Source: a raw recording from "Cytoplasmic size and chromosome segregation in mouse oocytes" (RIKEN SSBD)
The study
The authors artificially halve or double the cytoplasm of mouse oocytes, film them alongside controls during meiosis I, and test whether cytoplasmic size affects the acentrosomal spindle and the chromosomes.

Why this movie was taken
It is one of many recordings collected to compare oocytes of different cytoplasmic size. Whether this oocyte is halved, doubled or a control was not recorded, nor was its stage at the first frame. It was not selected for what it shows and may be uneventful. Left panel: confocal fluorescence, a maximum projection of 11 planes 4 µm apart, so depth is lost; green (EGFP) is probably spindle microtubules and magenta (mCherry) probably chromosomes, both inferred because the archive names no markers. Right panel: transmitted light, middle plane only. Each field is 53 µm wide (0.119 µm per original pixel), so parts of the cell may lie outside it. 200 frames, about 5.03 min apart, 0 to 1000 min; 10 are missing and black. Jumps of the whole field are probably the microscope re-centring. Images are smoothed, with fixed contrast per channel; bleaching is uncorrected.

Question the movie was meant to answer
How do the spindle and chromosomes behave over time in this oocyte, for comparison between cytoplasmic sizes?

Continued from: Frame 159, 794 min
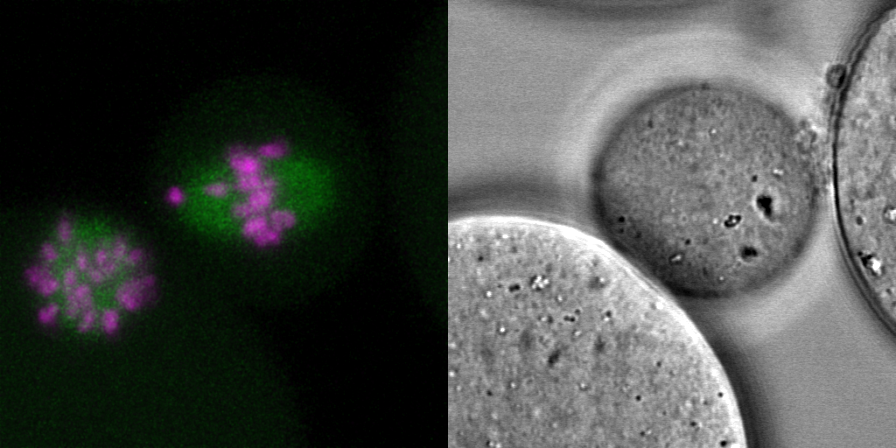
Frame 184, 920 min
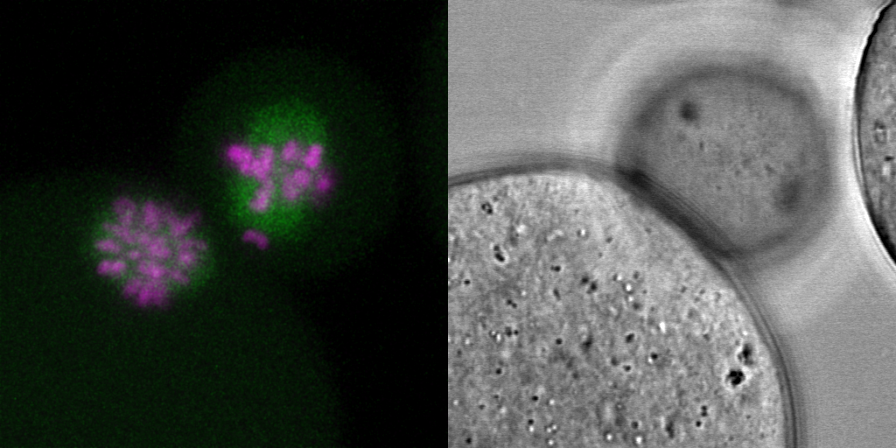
Our oocyte holds a bipolar, well-aligned meiosis II spindle, consistent with metaphase II arrest. The rosette tightens by 814 min, and from 834 to 879 min we see its edge: a plate about 13 by 6 µm across a barrel of probable microtubules roughly 16 µm long. By 920 min it faces us again as a disc of about 20 separate bodies, probably chromosomes still holding paired sister chromatids. This confirms the end-on reading of the earlier rosettes, so the wide one at 794 min probably reflected viewing angle more than loosening. No anaphase occurs, as expected if Emi2 restrains APC/C.

The neighbour's probable polar body also avoids anaphase, but its alignment stays faulty. Its plate becomes most distinct at 899 min, then loosens or tilts by 920 min, with a chromosome still beyond the same pole. Its spindle turns through about 65–70° while its dark inclusions circle the same way, so the whole body probably rolls, carrying the spindle along.

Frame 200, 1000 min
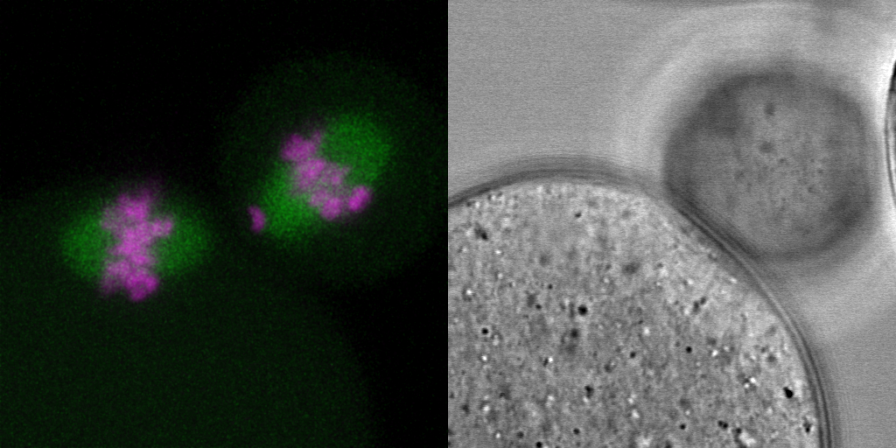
Our oocyte ends the recording at metaphase II, its spindle bipolar and still turning. The disc seen face-on at 920 min appears as an edge-on plate about 12 by 7 µm by 935 min, tilts, then is edge-on again by 985 min. The quick change with no lost chromosomes favours rotation over realignment. The plate is more ragged at 1000 min, about 13 by 8 µm across a spindle 18 µm long, which residual tilt could explain. Sister sets do not separate, as expected under Emi2-maintained arrest, though Emi2 is not measured here.

The neighbour's probable polar body also stays undivided. At 940 min its chromosomes stand side by side as bars along the spindle axis, which would fit paired sisters pulled toward both poles, though kinetochores are not marked. The array then tilts and shows as an irregular plate by 985 to 1000 min. A stray chromosome has been seen repeatedly near one pole since about 729 min and now lies about 9 µm from the plate, so it probably lacks a productive attachment toward the equator. The spindle turns back by about 40°, opposite to its earlier turn, and cortical dark patches drift with it, supporting whole-body rolling.

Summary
A mouse oocyte builds its meiotic spindle without centrioles, generally by sorting microtubules nucleated at organizing centres and near chromatin. This oocyte lost its nucleus by about 20 min, and its chromosomes surrounded a microtubule ball by 60 min, which elongated by about 106 min. The bivalents gathered into a loose belt by 191 min, near the cortex by 251 min, but formed a clear plate only by about 417 min. Anaphase began between 538 and 543 min, nearly 9 h after nuclear breakdown, and separated two chromosome sets. The furrow compacted the central spindle steadily, from about 4 µm at 578 min to under 1.5 µm at 628 min, with signal fading first on the oocyte side. Without re-forming a nucleus, the oocyte built a meiosis II spindle by 678 min, and its polar body moved away by about 698 min, suggesting completed abscission. A bipolar metaphase II plate was clear at 834–879 min and persisted to 1000 min without anaphase, as expected for Emi2-maintained arrest. The neighbour entered anaphase I earlier, by about 412 min.

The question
The movie answers this partly. It clearly shows the order and approximate timing of this oocyte's nuclear breakdown, prolonged loose alignment (to 402 min), plate (417 min), bipolar segregation (543–563 min), meiosis II assembly (678 min) and metaphase II (834–1000 min). No lagging chromosome was evident, but overlap prevented reliable counting, so accurate segregation is unproven. Projection and spindle rotation also make lengths and alignment approximate, and an open disc can be mistaken for misalignment.

Its size is only partly hidden. At the start the visible cortex fits a circle about 62 µm across; two other recordings of the set fit about 72–75 µm and a third about 56 µm, and mouse oocytes are usually 70–80 µm (PMC4728387). That is a little over half the volume of the larger two, so this was probably a halved oocyte. The treatment is unrecorded, and one cell cannot show an effect of size. A comparison needs recorded treatments, three-dimensional tracking and many oocytes.

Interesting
1. The neighbour's probable polar body is about 26 µm across, unusually large beside a parent whose arc fits about 55 µm, and holds a bipolar spindle with a chromosome near or beyond one pole from about 729 min. Ample cytoplasm may support spindle assembly without ensuring congression. I am confident of the spindle, less of the cause. Polar-body volume, kinetochore attachment and chromosome number could be measured together.

2. The two oocytes entered anaphase I about two hours apart despite sharing a field; ours began only as its neighbour had finished dividing. This could reflect different checkpoint duration, breakdown time or cytoplasmic size. The offset is clear, its cause unknown. Timing from each breakdown, with a securin reporter and Mps1 inhibition, would test it.

3. Our chromosome sets approached from about 26 to 17 µm as midzone signal vanished (633–663 min), before the polar body moved away. Midzone microtubules may act as a strut; polar-body rolling is equally plausible. I am unsure. Three-dimensional tracking with a membrane marker, plus laser cutting of the midzone, could distinguish them.

